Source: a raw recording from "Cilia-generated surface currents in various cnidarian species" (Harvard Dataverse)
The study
The collection supports a survey of whether and how cilia move water along the body surface of many cnidarians (corals, anemones, corallimorpharians, zoanthids, octocorals, hydrozoans, jellyfish and others). There are usually three specimens or colonies per species, with no recorded treatments or controls.

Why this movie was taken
It is one of three colonies of this brain coral, whose tissue covers skeletal ridges and valleys. A concentrated suspension of fluorescent beads (63-75 µm) was applied to the live colony; when is not recorded. Magnified colour video under red fluorescence lighting: beads are bright dots, clumps or clouds, and discs when out of focus. Cilia are not labelled and no tissue stain is recorded. Single view, orientation unknown; the round black border is the edge of the optics. About 19 µm per pixel (inferred). The excerpt covers 26.0 to 55.9 s of a 111 s video, 300 frames 0.1001 s apart (one in three kept, shrunk 4.5x, margins cropped). Beads can also move by sinking, leftover flow or animal movement, and can stick in mucus; whole-view shifts and focus or brightness changes can come from the camera or operator.

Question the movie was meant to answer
Do beads move along the coral surface, and if so where, in which direction and how fast?

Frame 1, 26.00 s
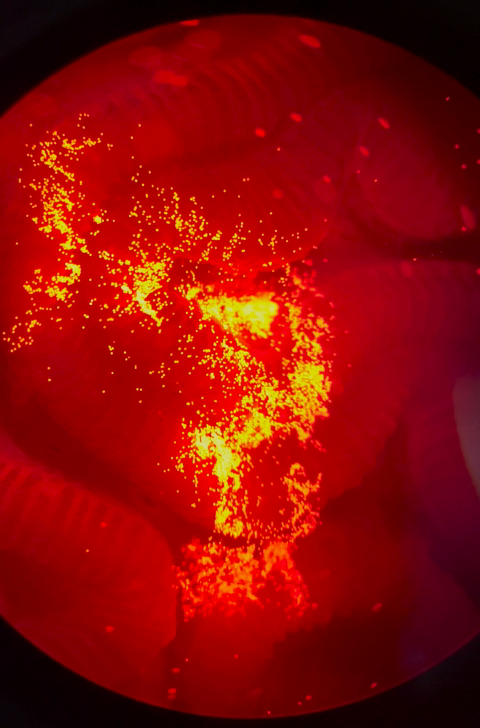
This is the living skin of a grooved brain coral, a colony whose polyps sit in rows and share meandering valleys, with their mouths along the valley floors. One continuous tissue sheet drapes the skeletal ridges, and the fine parallel stripes on several lobes are probably that tissue lying over the septa, the blade-like plates beneath. In corals generally, the outer epidermis carries beating cilia and secretes mucus. Together these can move water and particles, either bringing food to the mouths or clearing sediment off the colony. The cilia are unlabelled here, so the beads must reveal any current they drive.

At this moment the coral carries a patchy bead load. Beads lie singly and in dense clumps across a broad central lobe, and continue past a dark furrow onto neighbouring tissue, where they blur, probably because that surface sits at another depth. Whether the furrow is a polyp valley or the groove along a ridge top is unclear. Much of the surrounding tissue is nearly bare. The clumps and strands could reflect mucus binding, ciliary gathering or simply how the suspension landed, and one frame cannot separate these. The test is whether beads now travel consistently relative to the ridges, rather than sinking, drifting or shifting with the whole view.

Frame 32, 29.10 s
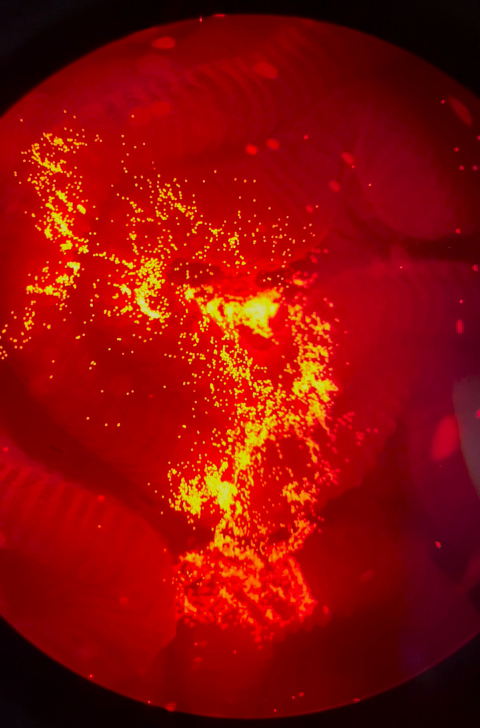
The coral's surface is now carrying beads outward in different directions from a quiet centre, while the ridges and septal stripes stay put, so this is neither a camera shift nor the colony moving. The dense clump on the lower lobe travels about 0.6-0.8 mm toward the far furrow in 3.1 s (roughly 0.2-0.3 mm/s), and the patch beyond that furrow extends further. On the lobe across the dark recesses, scattered beads creep up-left at about 0.1 mm/s, the opposite sense. The long strip of beads at the far upper left hardly moves, and a few beads fan out toward the lobe's right edge. The brightest mat, next to the recesses, barely moves and may be mucus-bound or lodged in a depression.

Blurred beads suspended above the upper part of the colony drift down-left, against the up-left traffic on the tissue beneath them. One shared bulk current therefore explains the pattern poorly. Outward ciliary transport, probably helped by loose mucus, fits better and would suit cleaning. Sliding down a convex lobe could look similar, since the slope is unknown.

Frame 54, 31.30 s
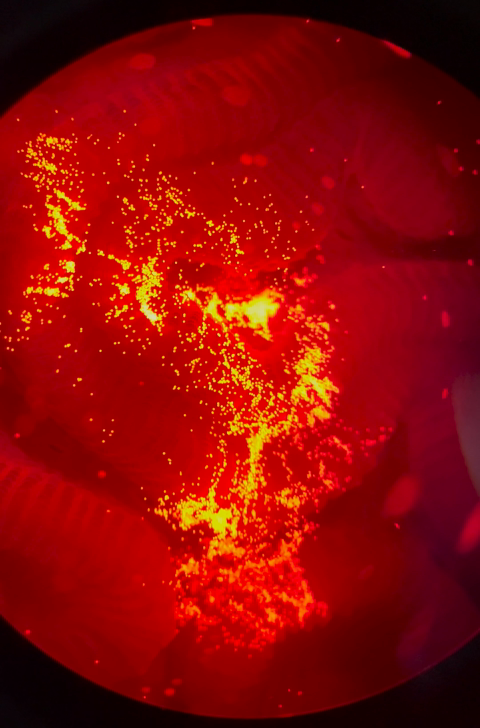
The coral keeps moving beads outward from the central lobe, and the persistence of that transport points to a surface process. The dense clump on the lower lobe advances another 0.4-0.5 mm in 2.2 s, about 0.2 mm/s, so it is already slowing as it nears the furrow. Behind it, beads speed up from about 0.1 mm/s near the central mat to 0.25 mm/s on the open lobe, and trailing beads are drawn out into narrow strands. Stretching like this would follow wherever surface flow accelerates, with or without mucus binding the beads; the mucus itself is invisible. Beyond the furrow the patch's right-hand corner barely moves as the clump closes on it, so transport there is probably slow or the beads are held. On the upper lobe, beads continue up-left at about 0.1 mm/s.

Toward the lobe's right edge, beads travel outward at about 0.2 mm/s and only now near the rim. Meanwhile, blurred beads suspended off that side drift leftward, against the surface traffic. That opposition argues against overlying water pushing the surface beads and strengthens the ciliary reading, but downhill sliding remains possible. The central mat still barely moves.

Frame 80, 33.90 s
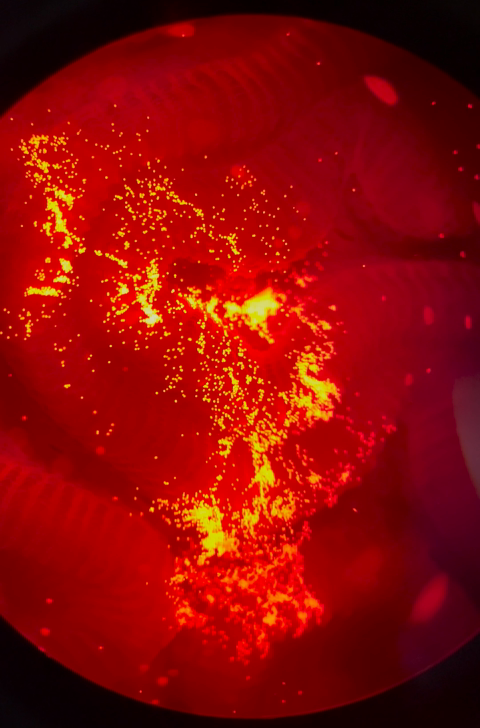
The coral is now clearing part of the lower lobe as well as moving beads across it. Between the central strand and the right-hand rim a bare patch opens, while beads gather into a band along the rim, and none visibly crosses the dark recess beyond. Their outward travel fades there, from about 0.2 mm/s to a few hundredths near the edge, so surface transport probably weakens or turns, or mucus holds the beads. The strand itself slides about 0.5-0.6 mm toward the lower furrow. The dense clump advances only about 0.3 mm, near 0.1 mm/s, so it is slowing as it reaches the furrow. To the left, scattered beads still creep outward, and the upper lobe keeps carrying its beads up-left at about 0.1 mm/s.

The suspended beads complicate the water argument. Large blurred ones off the rim travel down-left at roughly 0.6 mm/s, while a sharper one over the recess moves up-left, toward the lobe. Overlying flow thus opposes the rim beads but could assist the lower clump. Ciliary clearing best fits the outward spread, with sliding still possible.

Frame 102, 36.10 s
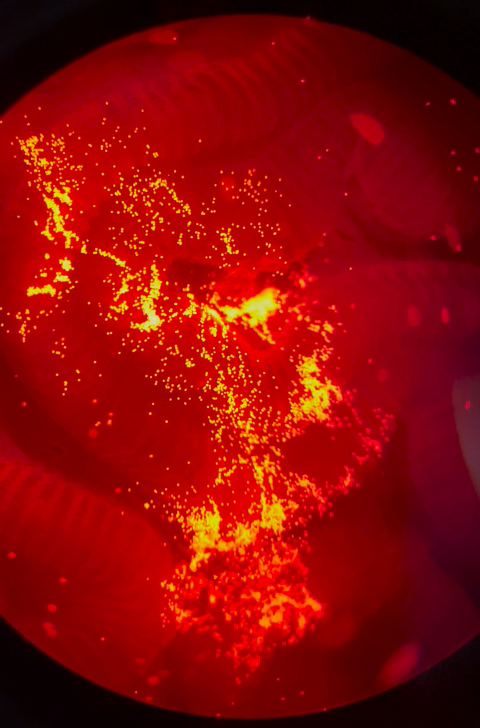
The coral is delivering beads to the margin of the lower furrow, where their transport slows and they pile up. The strand's dense core travels about 0.6-0.7 mm, at roughly 0.3 mm/s on the open lobe and nearer 0.2 once it approaches the furrow. The dense clump ahead of it gains only about 0.3 mm. Together they form an almost continuous band along this edge, whose left end sends a short tail over the margin toward the tissue beyond. The slowing recurs at the same place for successive loads, so it belongs to the site rather than to a fading pulse. Surface currents probably weaken or turn there, or mucus holds the load; beads sliding into a groove would stall too, so this does not separate cilia from gravity.

Beyond the furrow the patch's right corner is still fixed, while its lower tip lengthens slightly. Upper-lobe beads creep up-left at about 0.1 mm/s; the far upper-left strip and the central mat hardly move.

The sharp bead over the recess moves left at about 0.3 mm/s until it is lost among the rim beads. Water beside the lobe thus moves inward while beads remain massed at the rim, so overlying flow is unlikely to have carried them there.

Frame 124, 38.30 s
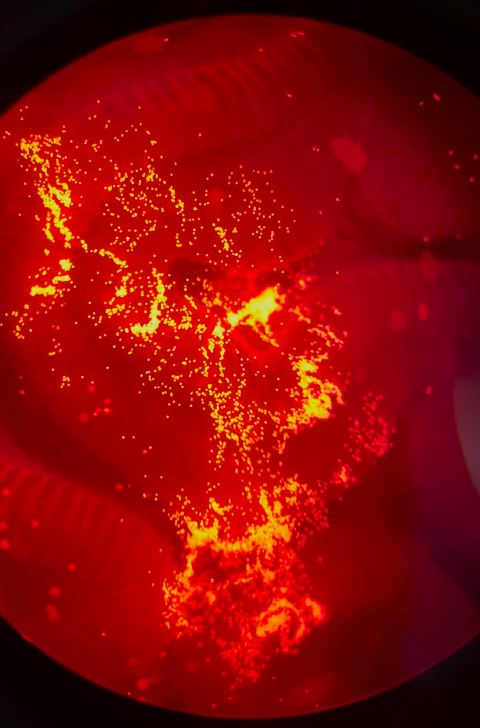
The coral is now clearing its lower lobe faster than new beads replace them, while the lower furrow margin holds most of what has arrived and leaks some onward. The strand's core advances only about 0.3 mm in 2.2 s (near 0.13 mm/s, from 0.3 on the open lobe). The beads behind it thin until the link to the central supply is nearly broken, although those still on the open lobe travel as fast as before; what has run low is the supply, not the transport. The band compacts into a narrow line, and its beads drift sideways along the margin at about 0.1 mm/s. At its left end a thin stream now runs over the furrow and joins beads on the tissue beyond, so this boundary slows the load without sealing it.

The central lobe carries its remaining beads in narrow strands with barer tissue between, perhaps along mucus threads or simply downstream of patchy clumps. Beyond the furrow, beads gather into a hooked arc while the right corner stays fixed.

The strip at the far upper left hardly advances, whereas the upper lobe's beads continue up-left at about 0.1 mm/s. At the right rim, outward travel has stopped. Blurred suspended beads off that side still drift left or down-left, roughly 0.2-0.3 mm/s, so overlying water remains a poor driver for the beads that reached the rim.

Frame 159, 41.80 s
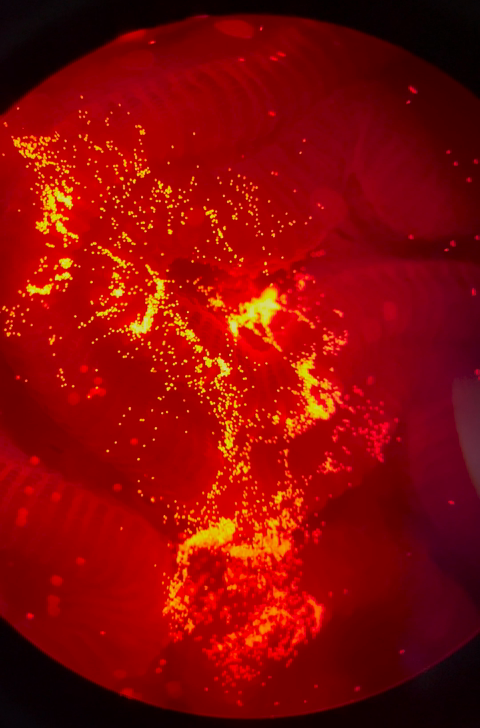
The coral is again loading the lower furrow, so the thinning supply was only a lull. Beads on the central lobe pass from a loose column to a strand roughly two-thirds as wide, and its tail spans the gap to the furrow band. Neighbouring beads on the open lobe run nearly parallel, so the narrow strand probably reflects a narrow source more than currents drawing it together; mucus threads or a shallow groove remain possible. A clump at its upper bend moves about 0.8 mm along the lobe, then nearly stops.

At the furrow margin, a trailing clump joins the left half of the band, making a dense bar whose front hardly advances, while its left end bends over the margin and continues as a stream onto the tissue beyond. The hooked arc there loosens, its right corner fixed. On the lobe's left flank, single beads that had travelled outward turn at the edge and run back along it toward the upper left.

Most right-rim beads now move back inward at about 0.06 mm/s, including a small clump that shifts about 0.35 mm. Reversal at an edge would fit a recirculating ciliary eddy; in other corals cilia make such vortices close to the tissue (PMC7200650), though smaller than this. Suspended beads drift leftward too, so water could also be pushing them. The central mat remains stationary.

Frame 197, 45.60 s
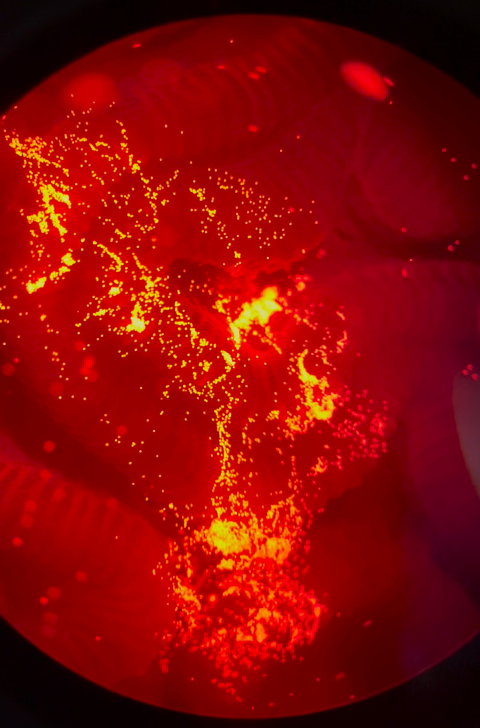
The coral's lower furrow is now concentrating beads sideways as well as holding them. The dense bar at its margin shortens into a rounded clump at the foot of the incoming strand: its left end draws in by about 0.6 mm, beads there reverse to move back toward the lobe, and its front stays nearly put, so the stream over the left end thins. The strand itself thins and lengthens. Such rounding would suit a contracting mucus load or converging ciliary currents better than simple sliding, though a dip could also collect beads. Beyond the furrow, beads fill much of the bare gap enclosed by the hooked arc, but whether they crossed or were redistributed locally is unclear.

Above the dark recesses beside the central mat, bead clusters keep moving up-left at about 0.1 mm/s, as this lobe's beads have from the start, while the clump below them barely shifts. Large blurred beads suspended nearby instead travel down-left, at roughly 0.4 mm/s for the nearest, so that water layer is not carrying them, although other suspended beads drift left. Rim beads continue slowly inward. On the left flank, beads arriving at the edge still turn and follow it toward the upper left, a bend that plain downhill sliding explains less easily. The central mat stays fixed.

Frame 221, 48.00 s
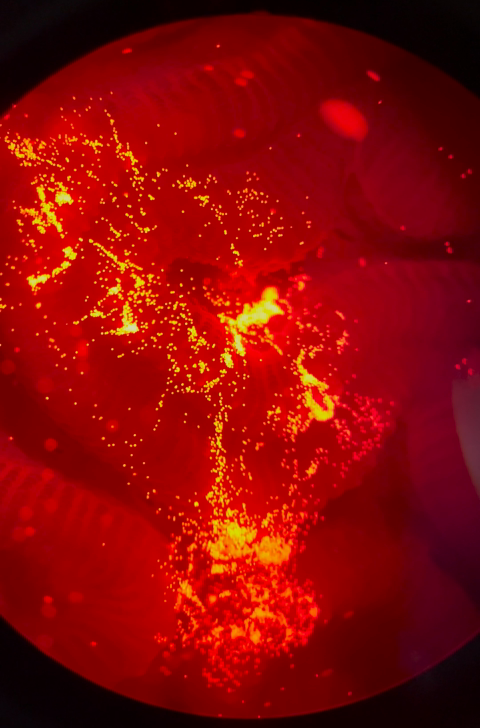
The coral is spreading beads across the lobe above the dark recesses, where different stretches of tissue now treat their loads differently. The bead clusters there continue up-left at about 0.1 mm/s, yet the small clump at the recess edge stays anchored, so the group stretches into an open trail. A clump that stays put while its neighbours leave suggests local mucus binding or weak ciliary flow at that edge. The nearby large suspended bead drifts down-left at roughly 0.35 mm/s, so the water at its level is not driving this traffic.

At the lower furrow, the two dense clumps draw slightly closer together, and beyond it the patch's right corner, long fixed, retracts by about 0.1 mm. Inward drawing from the margin fits a contracting mucus raft or converging ciliary currents, though beads settling into a dip remain possible.

Most right-rim beads still move inward at about 0.04-0.08 mm/s, so the return from that edge persists. The strand still links the lobe to the furrow, and the central mat stays fixed.

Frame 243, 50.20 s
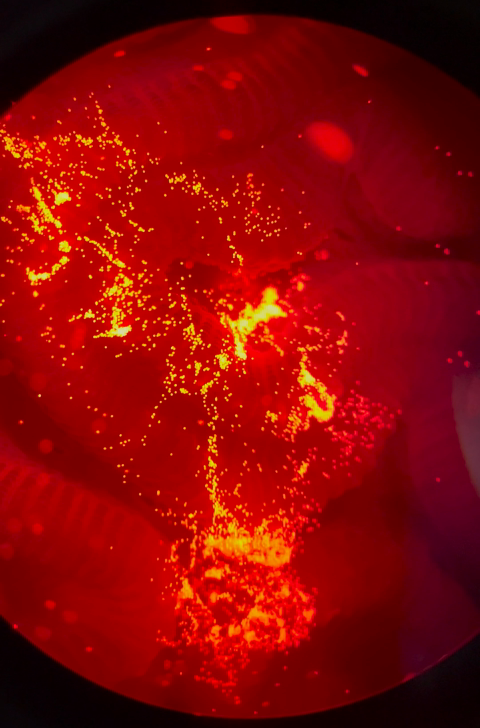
The coral's lower furrow stops rounding up its load and begins levelling it along the margin. Within about a second the left clump settles into line with the right one, and together they form a single flattened bar. Rounding that undoes itself so quickly is not specific to contracting mucus; beads drawn by the furrow-edge current or settling against a groove fit equally well. On the lobe, the incoming strand narrows to a thread and shifts slightly sideways, while its beads keep their speed of about 0.2 mm/s, so a sparser supply is travelling on much the same flow. Beyond the furrow, the lower tip lengthens by about 0.2 mm while the right corner barely moves.

Above the dark recesses, bead clusters still creep up-left at about 0.1 mm/s, away from the anchored clump. The large suspended bead falls down-left at about 0.25-0.3 mm/s, but several other suspended beads over the neighbouring lobe drift left or up-left. Overlying flow at other levels could therefore be helping this group, with mucus probably holding the stragglers, so ciliary transport is less certain here. Almost all right-rim beads move inward, at up to about 0.08 mm/s.

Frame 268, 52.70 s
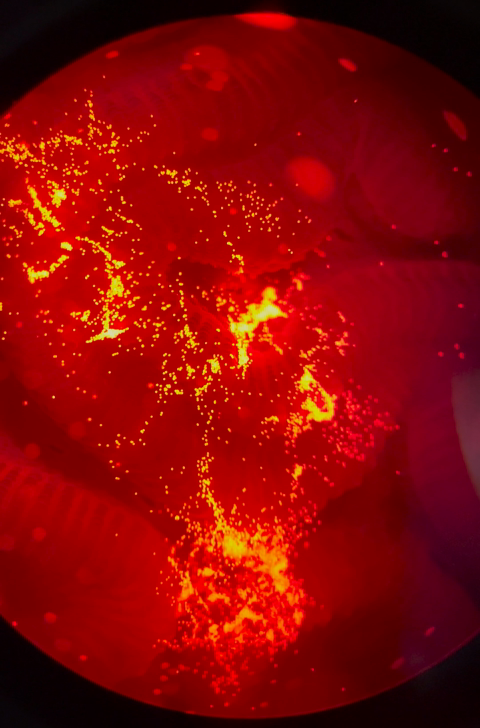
The coral's lower furrow margin is again concentrating its load at the foot of the strand, so the levelling was brief. The flat bar draws in from the left, thickens where the strand arrives, and tilts until its right end merges with the patch beyond. Beads at that end advance over the margin at about 0.08 mm/s while the patch's right corner retracts by about 0.2 mm, so the two loads are meeting from both sides. Converging ciliary currents or contracting mucus would do this, as could a dip.

On the lobe, the strand's beads slide about 0.4 mm toward the furrow (roughly 0.15 mm/s), and its upper end empties from behind to leave only a sparse trail to its supply, while the central mat stays fixed. Flow on the open lobe continues, though slower than the 0.25 mm/s of the first ten seconds, so the uneven delivery comes mainly from patchy supply rather than from transport switching on and off.

Above the recesses, clusters continue up-left at about 0.1 mm/s. Nearby, a sharp bead over the right-hand lobe travels up-left at about 0.4 mm/s, while the large blurred one falls down-left. Overlying flow thus remains a possible helper for those clusters. Rim beads still edge inward.

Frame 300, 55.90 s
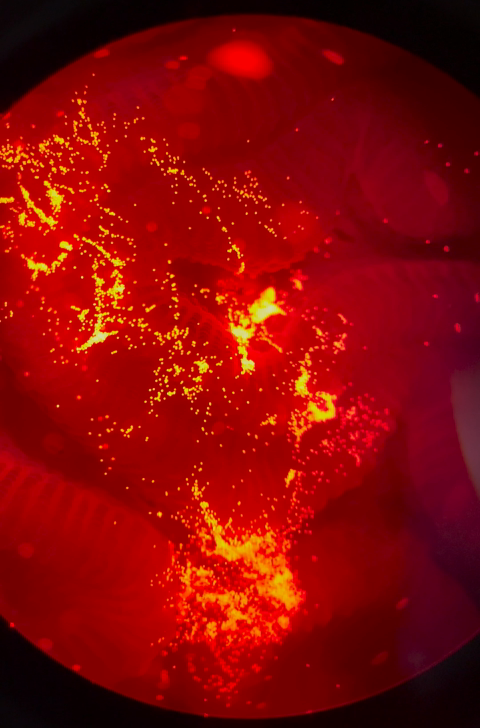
The coral's upper lobe is now combing its beads into lines along their direction of travel. Above the dark recesses, the loose group narrows into a diagonal band, while the leading clusters stretch into a file. Beads in the band and file move at about 0.1 mm/s, and the file's front bends toward the left without outrunning those behind. The clump at the recess edge stays anchored at the tail. Mucus threads drawn out between held and moving beads would do this, as would converging ciliary currents. Some suspended beads nearby drift left or up-left, so overlying flow may help, although two large ones fall down-left at about 0.3-0.4 mm/s.

On the central lobe, supply beads shift left by about 0.15 mm and the link to the furrow strand is nearly broken, so another load has run out while the remaining beads still travel at about 0.12 mm/s. On the left flank, beads reaching the edge turn and follow it toward the upper left at about 0.1 mm/s. The furrow bar now blends into the patch beyond and bare gaps there fill, which fits beads crossing, though compaction could contribute. Rim beads are almost still. The central mat stays anchored. Turning and doubling back at an edge favour a surface-driven flow over simple sliding, but cilia and mucus remain unseparated.

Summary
A continuous living tissue sheet covers this brain coral's ridges and valleys. In corals generally, its cilia and mucus move particles, but neither is visible here. At 26.0 s beads lay in patches over the central lobe, the upper lobe and upper-left tissue, and beyond the lower furrow. Throughout, beads spread outward from a quiet centre while ridges and septal stripes stayed fixed. A dense clump moved toward the lower furrow at about 0.2-0.3 mm/s, then slowed to 0.1 mm/s at its margin (31-36 s). Later loads slowed at the same place, and a thin stream crossed the margin's left end (36-42 s). The lobe thinned, and a narrow strand resupplied the furrow unevenly (41.8-52.7 s) while open-lobe speed declined to about 0.13 mm/s. By 55.9 s much of the lower lobe was bare and the furrow load had merged with the patch beyond. Upper-lobe beads moved up-left at about 0.1 mm/s from start to finish; the far upper-left strip hardly moved. Right-rim beads went outward until about 34 s, stalled, and mostly drifted back inward until about 53 s. Left-flank beads turned at the edge and followed it. The central mat shrank but its core stayed in place.

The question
The movie answers largely. Beads do move along the coral surface, outward from the centre: toward the lower furrow, slowly at first, at 0.15-0.25 mm/s on the open lobe (individual beads to about 0.35), and under 0.1 mm/s at the margin; and up-left on the upper lobe at about 0.1 mm/s. Divergent directions over a stationary colony rule out camera shift and one uniform current, and beads suspended over the upper lobe early on drifted the other way. The paths that double back at the left edge fit plain sliding poorly, and the two other colonies also show curving paths at similar or lower speeds, with closed loops in one. Ciliary transport is therefore the better reading but unproven: slope and mucus are unknown, nothing here stops the cilia, and overlying water could push the right-rim beads. Speeds are approximate because the scale is inferred.

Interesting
First, delivery to the furrow is uneven although the lobe's flow never stops, so bursts probably reflect patchy loads leaving the central supply, and the narrow strand a narrow source. I am fairly confident of the steady speed profile, less of the cause. Mucus could clump the supply: other corals gather sediment into mucus-laden patches that cilia carry to the colony edge (PMC5457406). Stain the mucus, and repeat with a fresh, even bead layer and the colony tilted.

Second, transport slows or turns at the lobe's edges: it piles up at the furrow, follows the left edge and reverses at the right rim. Confidence in the pattern is high, in the explanation low; a ciliary eddy, a groove or overlying water could each do part. Image cilia there at high speed and track sparse, neutrally buoyant beads alongside a surface height map.

Third, the central mat's core stays beside dark recesses that might be mouths, while beads leave around it. It could be a feeding site, a mucus plug or beads lodged in a dip, where mucus patches are known to stick in other corals (PMC5457406); I see no ingestion, so this is speculative. Identify the mouths in white light, then compare inert beads with food-coated ones and check the gut for beads.

